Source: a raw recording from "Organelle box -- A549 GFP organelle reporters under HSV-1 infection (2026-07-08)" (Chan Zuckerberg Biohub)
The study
Live A549 human lung adenocarcinoma cells, each well carrying one GFP-tagged organelle marker, are left uninfected or given mCherry-tagged herpes simplex virus 1 (HSV-1) at MOI 3 and imaged by spinning-disk confocal every 3 h. For this marker there are 21 infected fields (wells B5, C5) and 14 uninfected fields (A5, D5). Fields of one well may overlap and are not independent replicates.

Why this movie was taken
It is one infected field of that collection, not chosen for what it shows, and may be uneventful. Top left: GFP-tagged ATP1B3, a plasma membrane marker, as a maximum projection that may not span the full cell depth. Top right: label-free phase, one plane. Bottom left: the virus's mCherry, which fills infected cells, one plane. Bottom right: Hoechst (DNA), one plane. Seven frames, at 0, 3, 6, 9, 12, 15 and 18 h after virus was added; 0.351 µm per pixel. Contrast is fixed across this marker's movies; fluorescence is reduced in size and shown with gamma 0.7, and the brightest parts can saturate. Bleaching, drift and focus are uncorrected. Cells can move, divide or detach unseen between frames.

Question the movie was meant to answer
What, if anything, changes in the ATP1B3 signal, cell shape, viral mCherry and nuclei over 18 h after virus is added, and how does this compare with uninfected fields?

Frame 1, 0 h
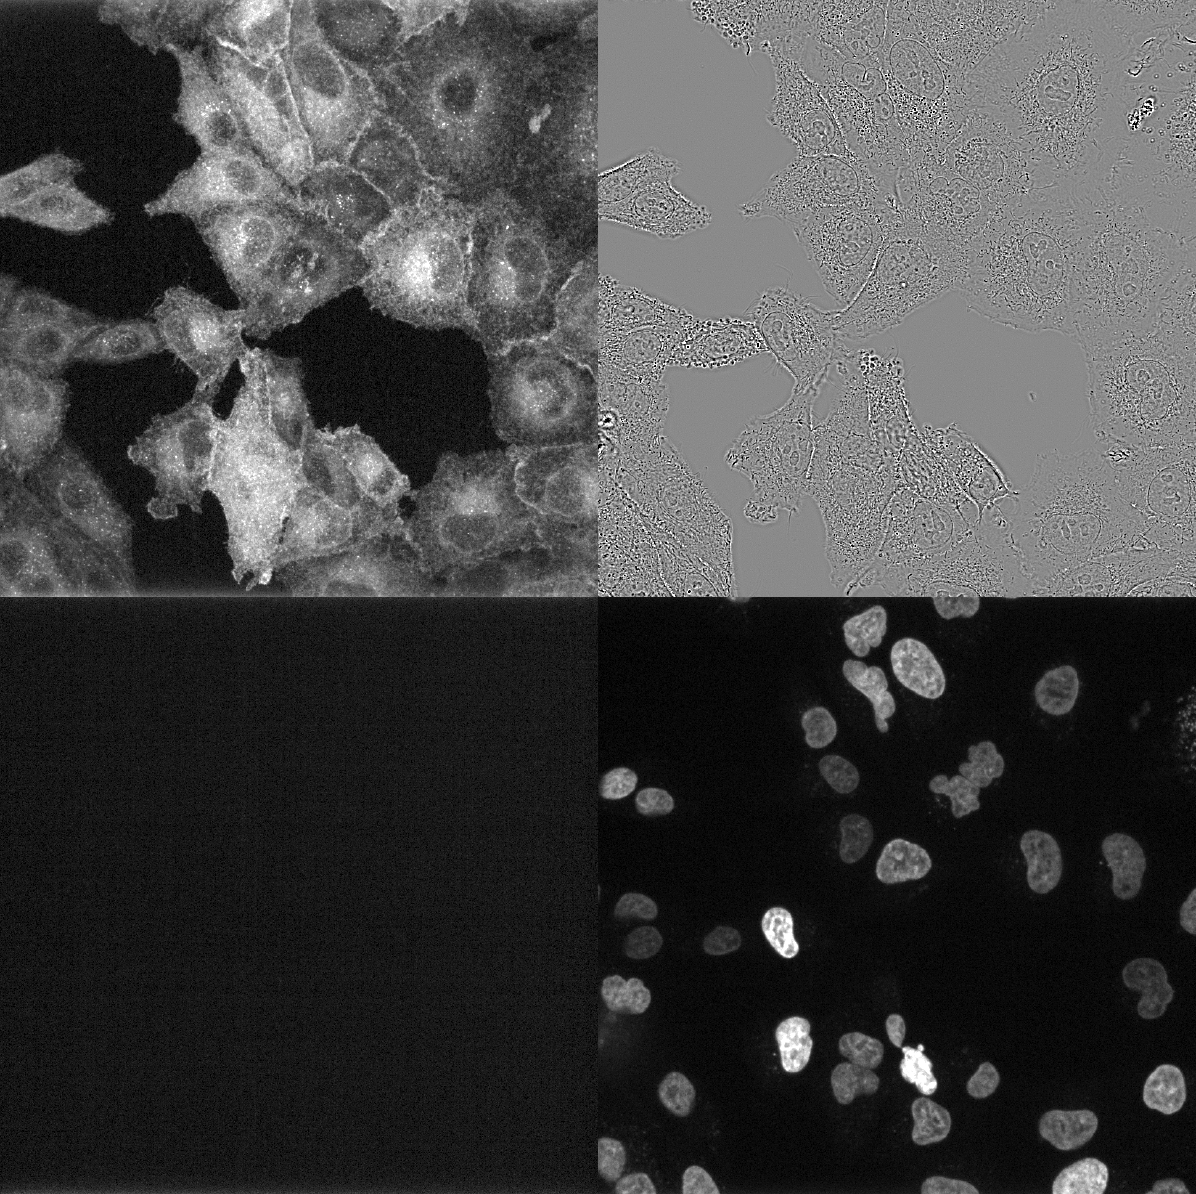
These A549 cells are spread epithelial cells in loose islands, and each keeps its sodium and potassium gradients with the Na⁺/K⁺-ATPase. ATP1B3 is a β subunit of that pump: β subunits are known to help the catalytic α subunit fold, leave the ER and reach the surface, so the tag reports both plasma membrane and protein still in transit. Here ATP1B3 lines many cell-cell contacts and the ruffled, spiky free edges, with puncta and a brighter zone beside many nuclei that are probably Golgi and endosomes. Because this is a projection, upper and lower membrane also adds to the haze over the cell body. Cells differ widely in ATP1B3 level before any infection effect.

HSV-1 is known to fuse with the cell, send its capsid along microtubules to the nucleus, and express its genes there in a cascade. The experiment asks how that takeover alters the cell surface, shape and nucleus.

At 0 h no cell shows mCherry above background, as expected before viral expression; this cannot tell whether virions have attached. Cells are flat and adherent, with nucleoli visible in phase. Most nuclei are smooth ovals with textured chromatin, but some are already lobed, and a few are bright, one of them compact and irregular, so such shapes later are not by themselves viral.

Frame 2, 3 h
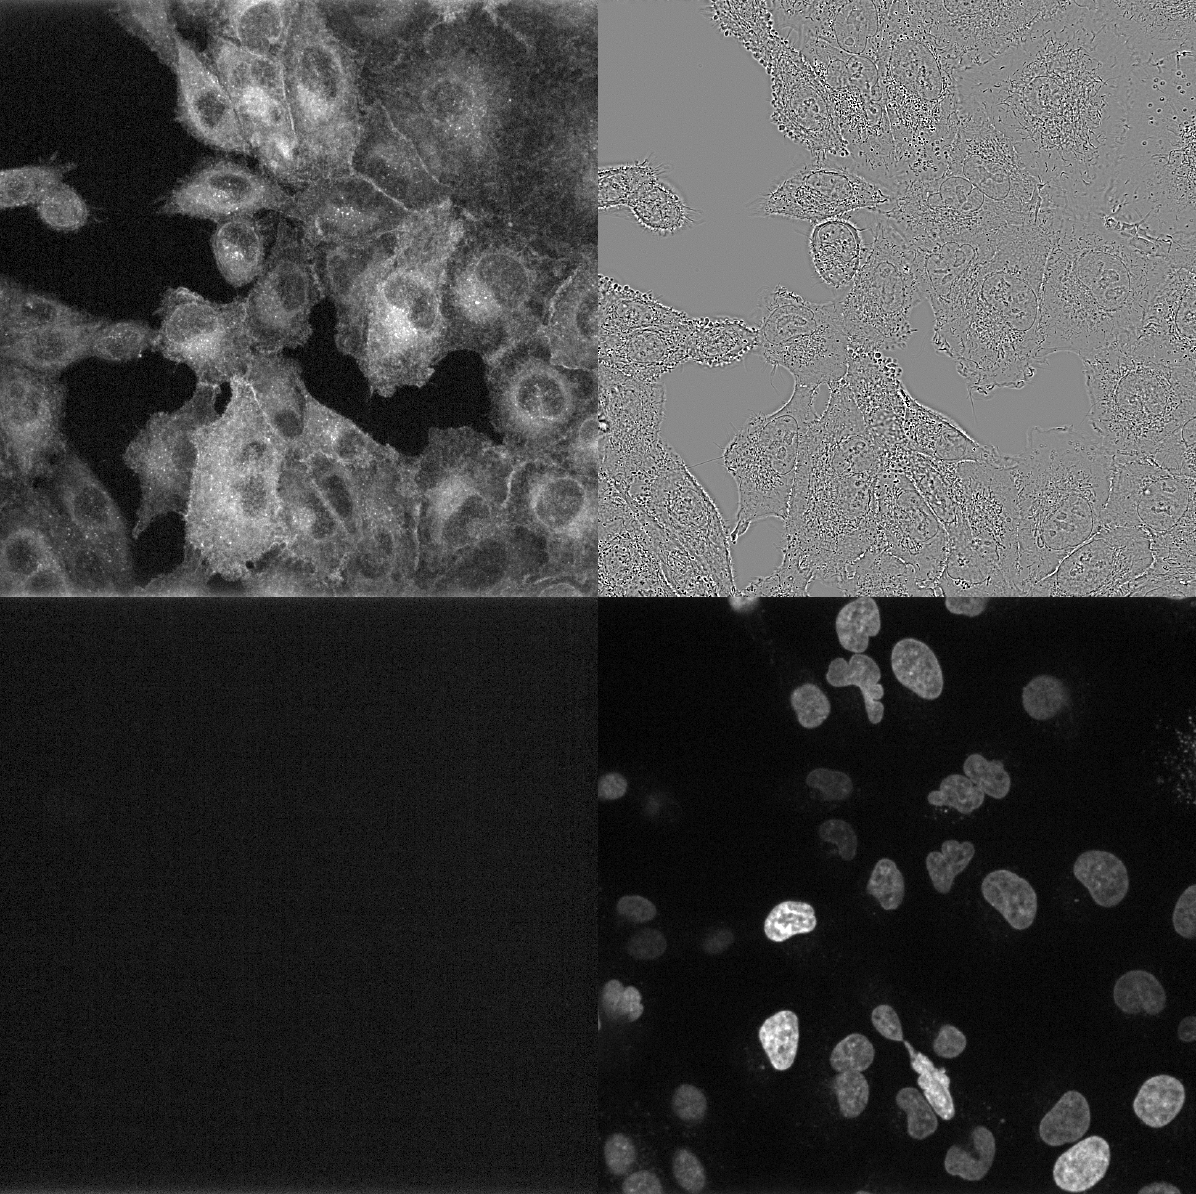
HSV-1 expression is just becoming detectable in one cell: within the separate pair, the member nearer the gap carries a very faint mCherry signal that was absent at 0 h, while its partner and the rest of the field stay at background. Elsewhere HSV-1 is known to be delivering genomes and starting early genes at this stage, so the reporter may simply lag.

Cells bordering the central gap advance into it behind ruffled, ATP1B3-lined edges, as motile A549 cells can do without virus. Others contract: one beside the gap has become small and rounded, its neighbour spindle-shaped, and the pair has pulled in, leaving spiky projections, probably retraction fibres. Their dim Hoechst fits nuclei lifted out of the single plane, and the rounded cell's uncondensed nucleus argues against mitosis. That rounded cell has no mCherry, so early viral rounding is possible but unproven.

ATP1B3 remains at edges and in perinuclear puncta, and its level over the cells is about 13% lower, a small drop that two uninfected fields do not share. The compact bright nucleus has stretched, with a thread reaching toward a small neighbouring nucleus, possibly a chromatin bridge.

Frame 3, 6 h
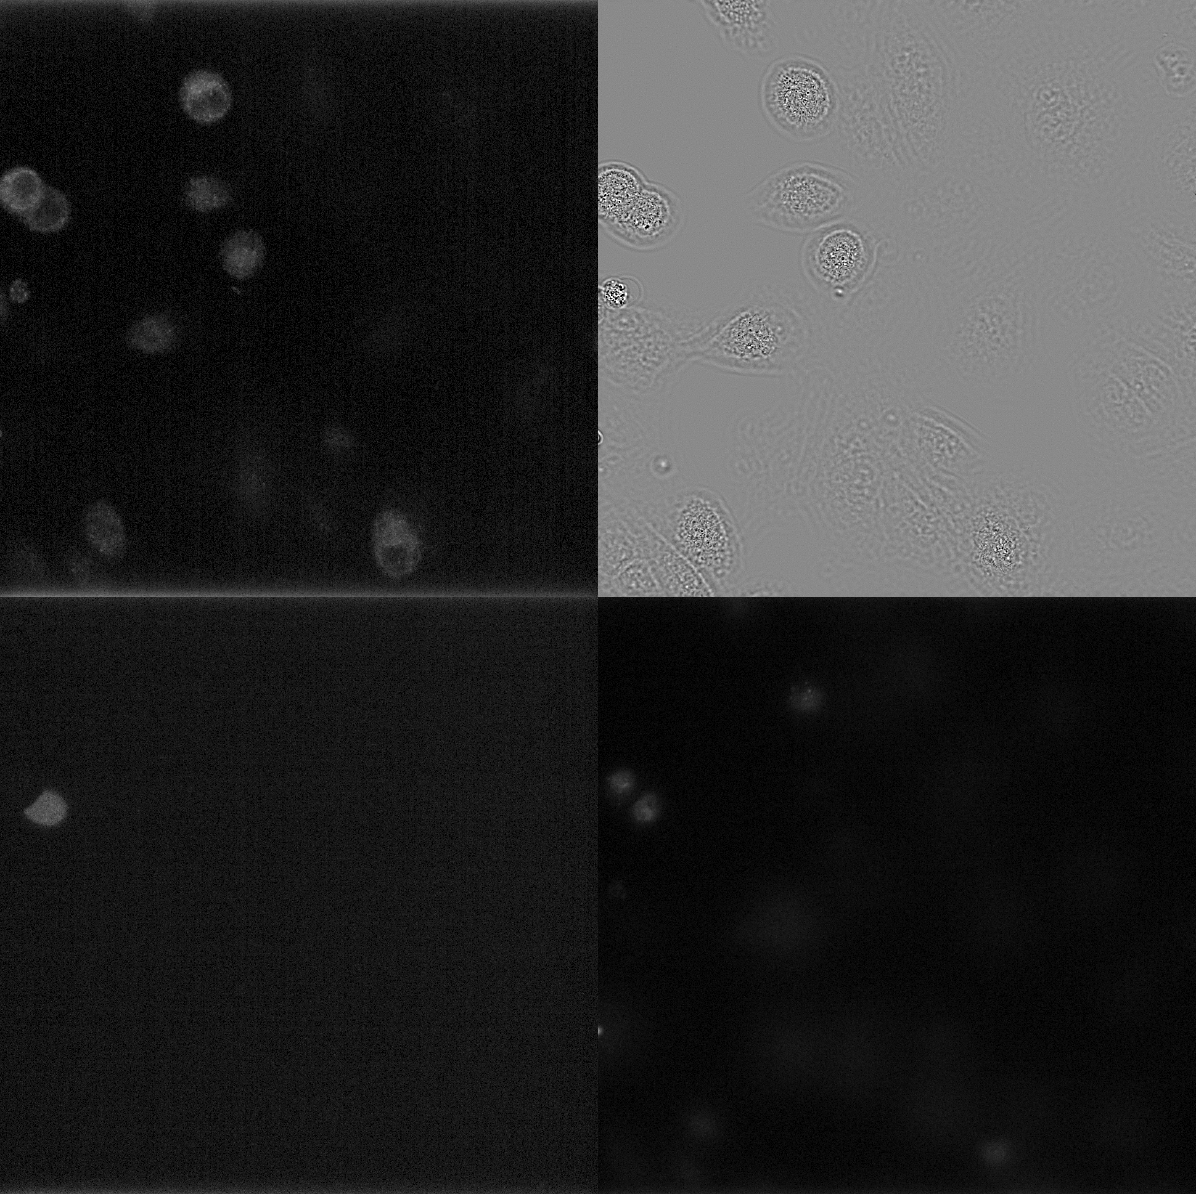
HSV-1 product now builds up strongly in one cell: the pair member that was barely positive at 3 h is about ten times brighter in mCherry, while its touching partner stays dark, though both bodies and nuclei are in view. Viral expression is therefore well under way here by 6 h, with unequal timing or uptake between neighbours.

Cells have also rounded up. Both pair members are now nearly spherical, and a spread cell at the upper island edge has become a ball. The cell beside the gap stays round, and others are drawing in. HSV-1 is known to loosen adhesion and reorganise the cytoskeleton, but these other rounded cells lack mCherry, so rounding either precedes detectable reporter or has another cause. Uninfected fields keep spreading over the same period, which favours infection.

The apparent loss of ATP1B3 and nuclei elsewhere is not biological: focus sits above the monolayer, so only tall cells are captured. Flat cells remain as faint phase outlines, and their ATP1B3, mCherry and chromatin cannot be judged.

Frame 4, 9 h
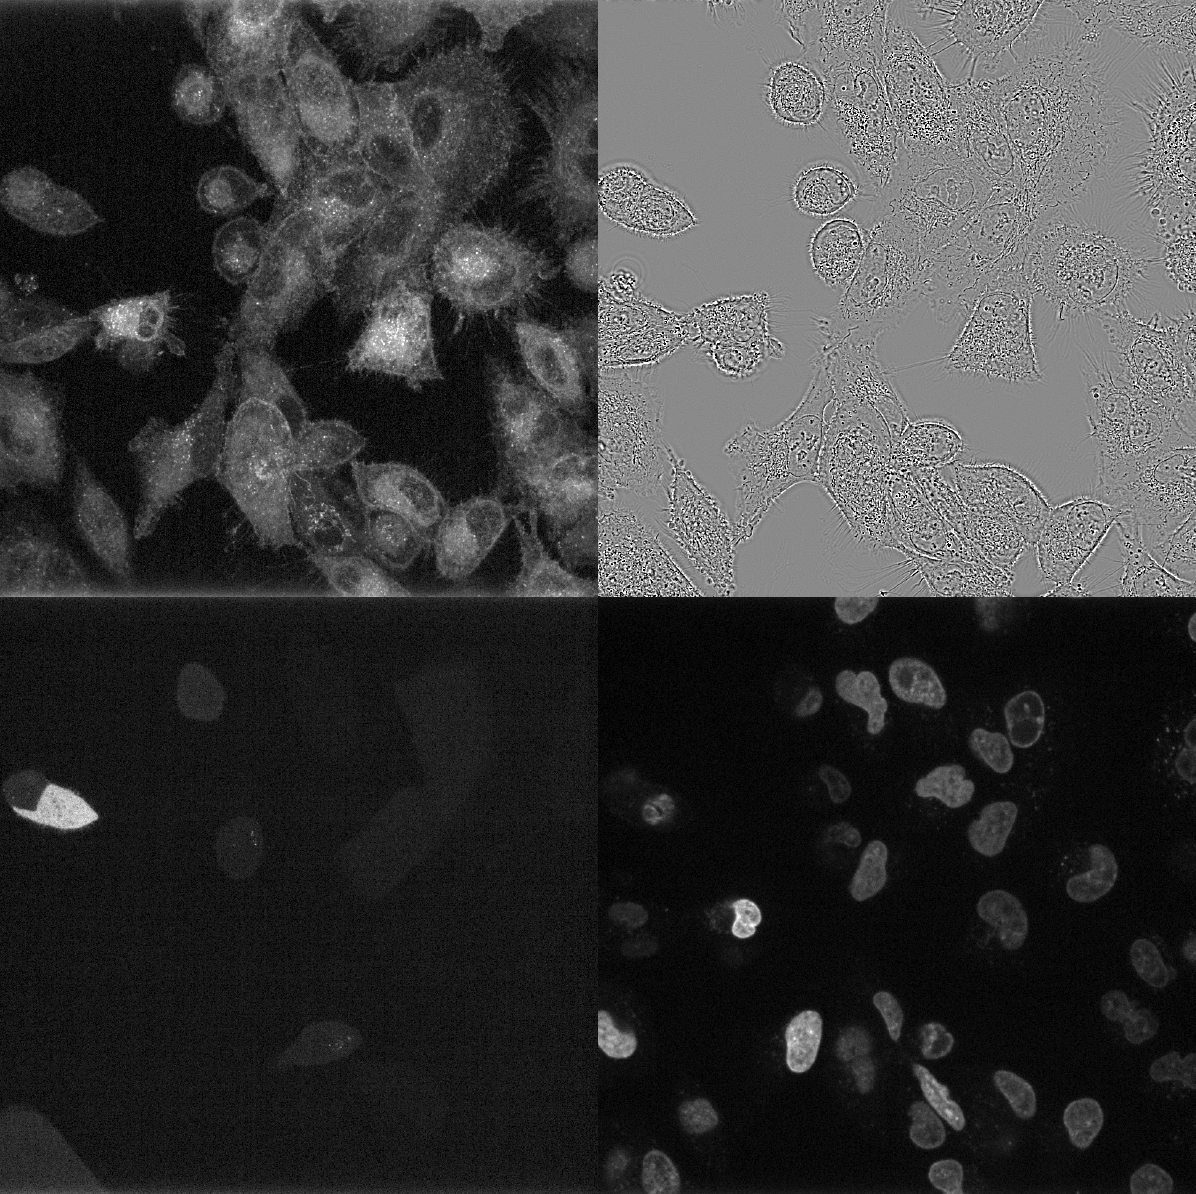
HSV-1 gene expression is spreading and strengthening. The first mCherry-positive cell now glows about ten times brighter, and its once-dark partner is weakly positive. Faint mCherry also fills two of the three round cells beside the gap and upper island edge, favouring rounding before detectable reporter in those two. The third stays dark, while several flat cells are faintly positive, so shape and reporter are not tightly coupled. The brightest cell has become elongated and pointed, so its rounding was partly reversible.

In that cell and two weak expressers, Hoechst is patchy or concentrated at the nuclear rim. HSV-1 replication compartments are known to displace host chromatin this way (PMC5378911), and that probably begins here, though some mCherry-dark nuclei look similar. One weak lower-island cell has small mCherry points over its nucleus.

With focus restored, ATP1B3 still marks contacts, spiky edges and perinuclear puncta, but its level over the cells is only about half that at 0 h. Uninfected fields stay near their starting level, so the virus-exposed cells are probably losing the pump subunit. Most are still mCherry-dark, so the loss runs ahead of the reporter.

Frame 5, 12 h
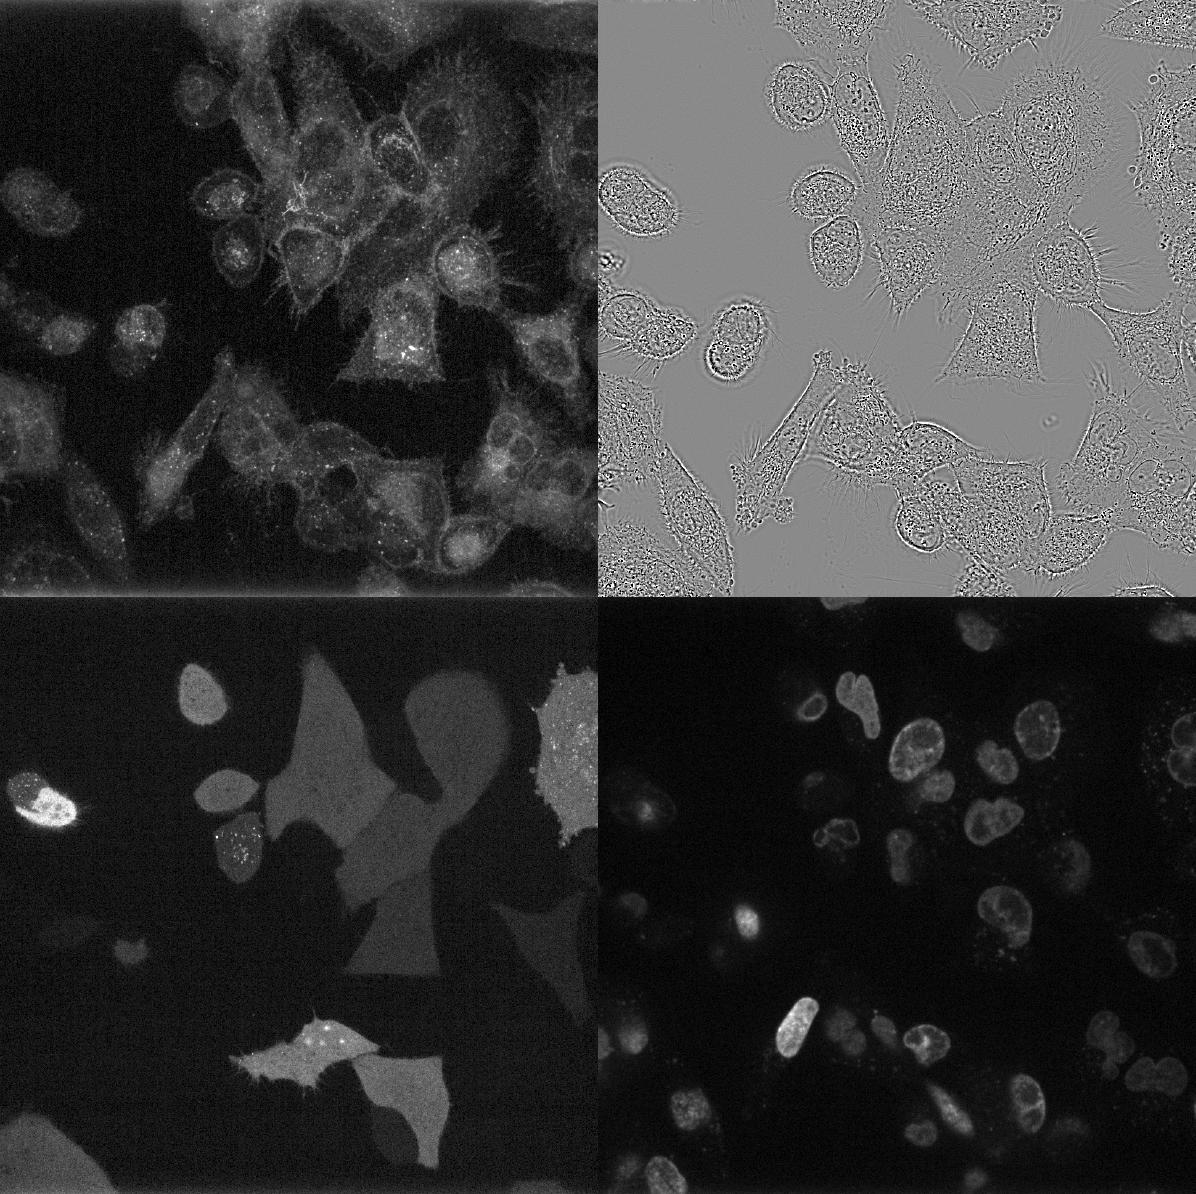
Viral expression has broadened sharply: mCherry now clearly fills several flat cells of the upper island that were barely above background at 9 h, along with others at the right edge and in the lower island. All three round cells by the gap are now positive, so all rounded before detectable reporter. Yet many positive cells remain broad and attached, so viral expression does not force immediate rounding.

In several positive cells Hoechst forms a rim around a dim interior, which strengthens the case for growing replication compartments pushing host chromatin outward. The mCherry points over the lower-island nucleus have grown into distinct spots; the lowest round cell and the right-edge cell also carry spots, all of uncertain identity.

ATP1B3 has fallen to about 40% of its starting level, against 90–95% in uninfected fields, so bleaching cannot explain most of it. What remains is more punctate and often perinuclear. Internalization, stalled export or host shutoff could each do this, and mCherry-dark cells dim too. The ATP1B3-rich cell with the bright nucleus has rounded while still mCherry-dark, but the neighbour pressed against it is now positive.

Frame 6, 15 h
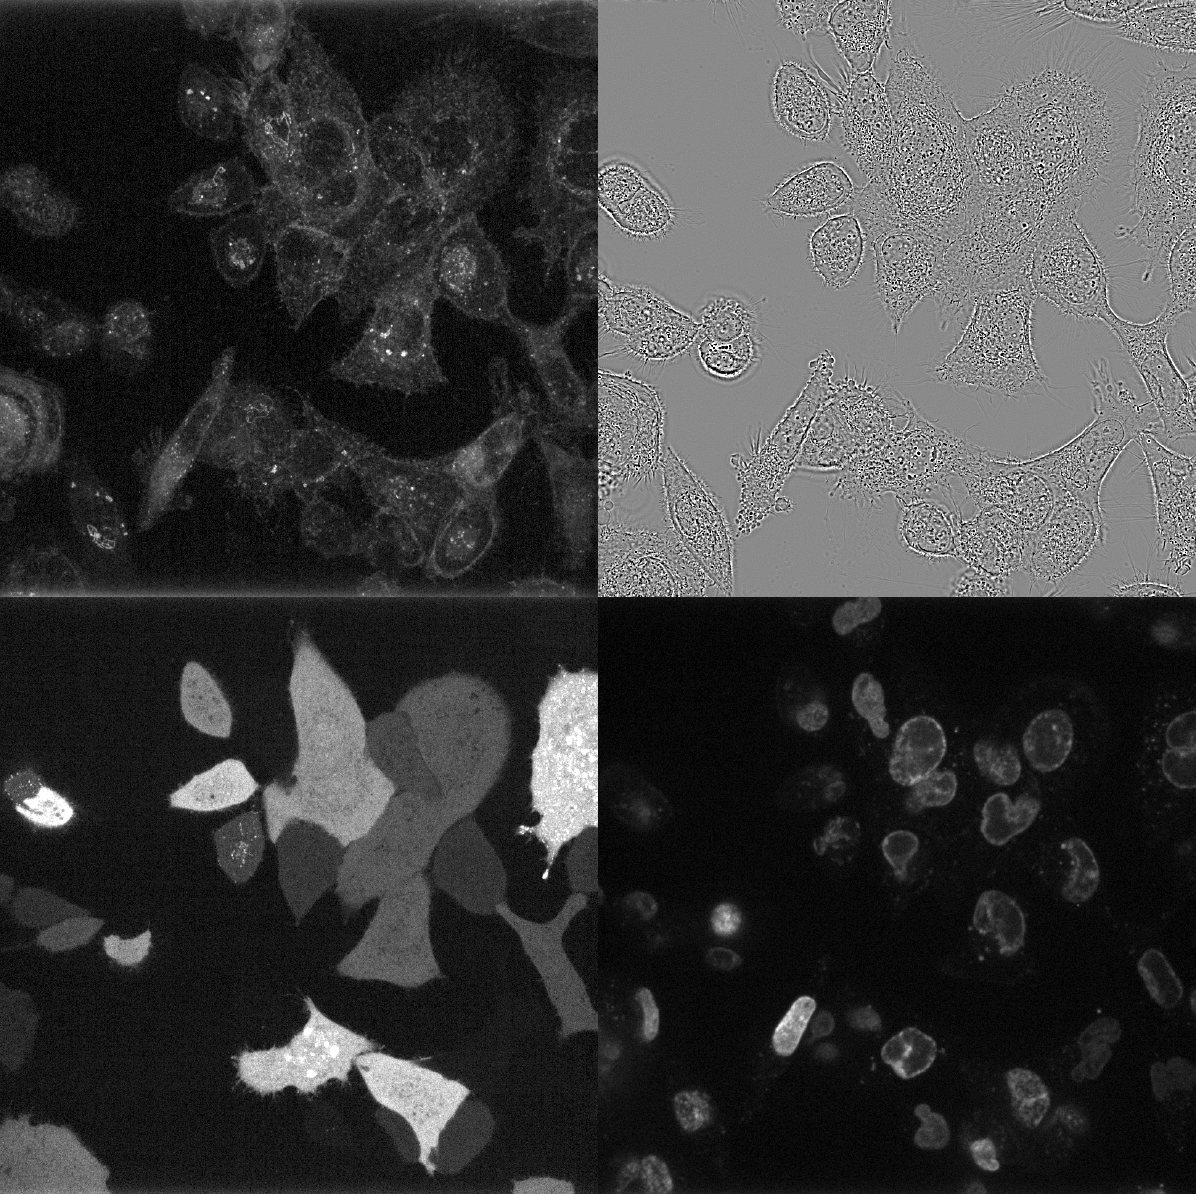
HSV-1 expression keeps accelerating and recruiting cells. Nearly every earlier positive has more mCherry, and several dark upper-island cells now fill weakly, including the spiky one, which has flattened as it turned positive. Rates differ: the middle round cell by the gap overtook its upper neighbour and became pointed, so rounding is again reversible. Another cell at the right has shrunk from a triangle to a thin, branched shape, consistent with cytoskeletal retraction.

Rim-like Hoechst with a dim interior is now seen in many positive nuclei, while the elongated mCherry-dark cell keeps an evenly bright nucleus. That contrast supports chromatin displacement by replication compartments. The mCherry bodies over the lower-island nucleus have grown, and those in the right-edge cell persist, perhaps viral protein accumulations.

ATP1B3 falls to under a third of its starting level and fades at edges and contacts, leaving bright perinuclear spots and loops. Uninfected fields keep at least 84% and show no such loops, so disturbed Golgi or endosomal traffic fits better than bleaching. Loops also occur in an mCherry-dark cell and in one barely positive, so this change may come before much reporter.

